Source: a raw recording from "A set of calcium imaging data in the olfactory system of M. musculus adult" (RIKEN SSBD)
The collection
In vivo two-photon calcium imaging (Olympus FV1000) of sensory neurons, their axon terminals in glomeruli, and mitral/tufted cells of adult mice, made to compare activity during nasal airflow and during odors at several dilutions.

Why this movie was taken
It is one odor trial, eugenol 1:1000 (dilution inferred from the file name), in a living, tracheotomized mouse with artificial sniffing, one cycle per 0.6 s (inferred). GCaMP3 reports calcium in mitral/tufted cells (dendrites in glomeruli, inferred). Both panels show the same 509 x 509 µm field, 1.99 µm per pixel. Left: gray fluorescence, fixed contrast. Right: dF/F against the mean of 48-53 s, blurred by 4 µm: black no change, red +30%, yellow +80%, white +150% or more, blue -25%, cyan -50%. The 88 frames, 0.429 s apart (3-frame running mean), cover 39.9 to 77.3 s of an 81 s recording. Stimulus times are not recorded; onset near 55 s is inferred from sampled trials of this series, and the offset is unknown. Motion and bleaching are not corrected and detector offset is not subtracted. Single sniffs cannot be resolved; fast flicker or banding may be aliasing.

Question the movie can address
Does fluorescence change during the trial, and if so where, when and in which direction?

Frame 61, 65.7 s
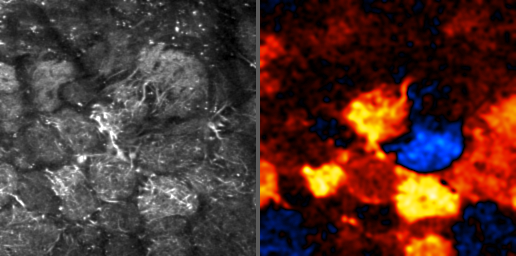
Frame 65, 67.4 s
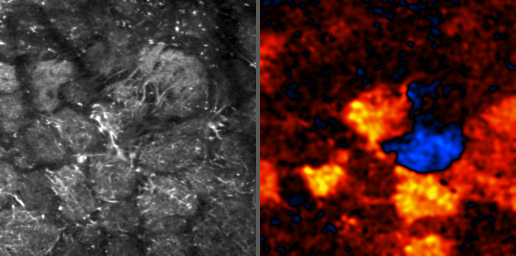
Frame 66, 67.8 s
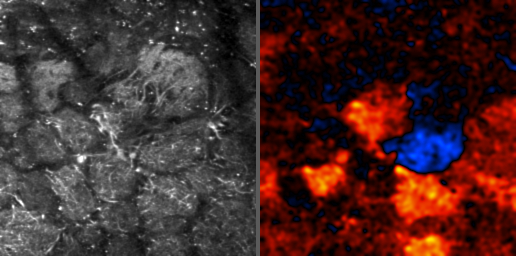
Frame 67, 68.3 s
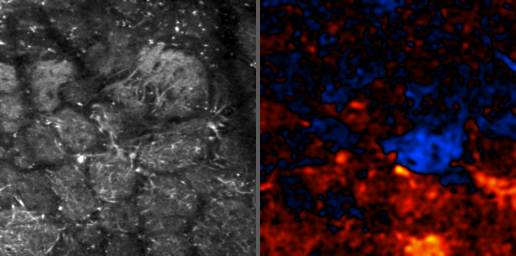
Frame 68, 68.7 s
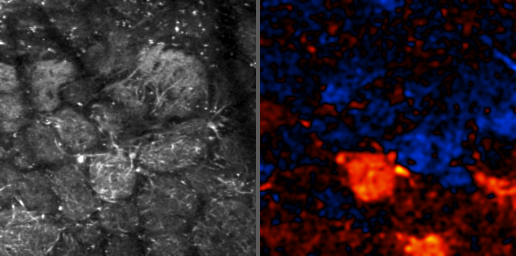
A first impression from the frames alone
A border body seems to switch on about 3 s before the round glomerulus bursts. Seen: the suppressed elongated tuft has a smooth lower left outline at 62.3 to 64.4 s. From about 65.3 s a small positive body notches that outline, and it is clearer at 66.6 to 68.3 s while the round tuft is fading. After 68.7 s a bright body at the same corner is part of the burst. It is separate from the two compact bodies already described, and from the end of the fan's stalk, which lies farther left. Inference: it could be an external tufted or other juxtaglomerular cell that leads the network into its burst, possibly escaping inhibition first. Loss of nearby suppressed signal or a small tissue shift could also create the notch.

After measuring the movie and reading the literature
Border cell brightens early, not a burst trigger
One cell beside an olfactory-bulb glomerulus brightens slowly during the odor in all three trials, but in only one does it clearly exceed its starting level seconds before the glomerulus becomes active again, so the movies give no sign that it sets off that activity.

The reader saw a small body at the corner of the round glomerulus light up about 3 s before that glomerulus burst. The test that counts against this comes first: the early positive notch is present in 1 of 3 trials. The body passes its 48-53 s reference 6.9 s before the burst in movie 5, one frame before in movie 4, and two frames after in movie 6. With a longer reference the movie 5 lead shrinks to 4.3 s and the movie 4 lead grows to 1.3 s. Ablation or photostimulation, needed to show a cause, cannot be done on these files.

What is seen is one cell: a compact soma about 10-12 um wide on a thin process entering the round glomerulus. It brightens during the odor in 3 of 3 trials, by 1.05, 2.88 and 0.93 display percent per second, while the round tuft and process fade and the elongated glomerulus is nearly flat. Only one other compact body and this one stand out among 145-147 bright spots, and other local backgrounds give the same climb. Motion and a depth index do not account for it, although depth differs between trials.

The cell is restless before the odor, and this limits the claim. The climb exceeds all its own pre-odor windows only in movie 5; in movies 4 and 6, 11% and 39% of windows are as steep. The fall at odor onset is downward in 3 of 3 trials but beyond the pre-odor range in 2 of 3, one marginally. The shared timing across trials favours an odor effect, but chance is not excluded.

The trigger reading is not supported. At the sharp step the body is first in movie 4, the round tuft first in movie 6, and movie 5 is unclear. Before the odor the body reached higher than just before the burst in 3 of 3 trials; in 2 the round tuft stayed at baseline. In movie 5 the round tuft was slightly raised and correlated with the body at 0.71, which speaks for some coupling or shared drift. The burst coincides with collapse of an odor-excited glomerulus, half-fallen at frame 66 in 3 of 3 trials, so it looks like an offset event (inference; no valve record).

The nearest paper opened, PMC3578271, describes suppressed juxtaglomerular cells that rebound after odor; slow responses to long odors are also published (PMC4219419). What is left is a climb beginning during the odor in one cell, and a process that brightens at onset in 3 of 3 trials while the soma falls. Ownership of the process, spiking, inhibition and cell type are untested. The source paper could not be reached.

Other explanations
1. Body triggers the round burst (about 0.05). The decisive tests, ablation or photostimulation, cannot be run. Order at the sharp step: body first in movie 4 (largest steps frame 67 against 68), round first in movie 6 (round 67, body 70), no clear body step in movie 5. Pre-odor the body exceeded its 65-67 s level in 3/3 trials; the round tuft stayed at baseline in 2/3 (movies 4, 6). For the rival: in movie 5 the round tuft was mildly raised (31.0 against 27.1) at the body's pre-odor peak, and the two correlated at 0.71 pre-odor, against 0.0 and -0.09 in movies 4 and 6; that high is at the movie's first frame, and the ring also correlates at 0.81, so shared signal or drift is possible.
2. Spontaneous fluctuation of this cell, by chance alike in three trials (about 0.2). For: a check windows above. Against: same direction at the same time in 3/3.
3. Focus or tissue shift (about 0.1). For: focal plane differs between trials; the soma is poorly sectioned in movie 4, and its post-69 s level there goes with a depth-index change (-0.65 to -0.48). Pre-odor, body and depth index correlate at -0.53 in movie 4. Against: ramp-time in-plane shift at most about 0.2 px and depth-index change about 0.01-0.04; in movies 5 and 6 it moves toward the plane where the body is dimmer. Local depth change is not excluded.
4. Loss of nearby suppressed signal (about 0.05). Tip and core are flat or slightly falling; the ramp survives three separate backgrounds. It may add to the dip: with the right-hand background the dip shrinks to -6.5, -2.7, -12.4.

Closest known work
Nearest: PMC3578271 (opened, passages): mouse juxtaglomerular neurons in vivo; 12% of responding cells inhibited, 3% OFF; inhibited cells are tonically active, resume after odor, and 4/7 rebound above prestimulus level, varying between trials. Same: suppression, recovery, overshoot beside a glomerulus. Left as new: a climb that starts while the odor is still on, in one cell.
PMC4219419 (opened, passages): responses to long odors include slow rise and persistent increase; mitral off-responses, rarely in interneurons. Same: multi-second dynamics. Differs: no fall-then-climb cell in the passages read.
PMC8059884 (opened, passages): slow facilitating, suppressed and biphasic glutamate signals onto mitral/tufted tufts; tufted somata follow their glomerulus, slightly slower. Differs: here soma and attached process differ.
PMC6597857 (opened, passages): detecting suppression depends on baseline that fluctuates within a trial. Same caveat as here.
PMC6620393 (search result only, not opened): vasopressin tufted cells mainly inhibited by nerve stimulation.

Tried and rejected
Trigger reading: step order differs; pre-odor rises without a burst in 2/3 trials, the third ambiguous. Motion: registered. Depth drift: index from movies 4 and 6, unlikely for the ramp, possible for movie 4's late level. Neuropil: ring and three other backgrounds. Pre-odor null: ramp exceeds it in 1/3, dip in 2/3. Saturation: frames 77 (movie 4), 75-87 (movie 5), 70-88 (movie 6), so post-burst levels are underestimates but the ramp is unaffected. Specificity: scan of 145-147 spots.
Could processing cause it? The 3-frame mean blurs order by about one frame, so movie 4's one-frame lead is not interpretable. The 48-53 s dF/F reference creates the timing of the notch in movie 5. The single optical plane changes how much soma is seen per trial. The excerpt starts at 39.9 s, limiting the pre-odor null.

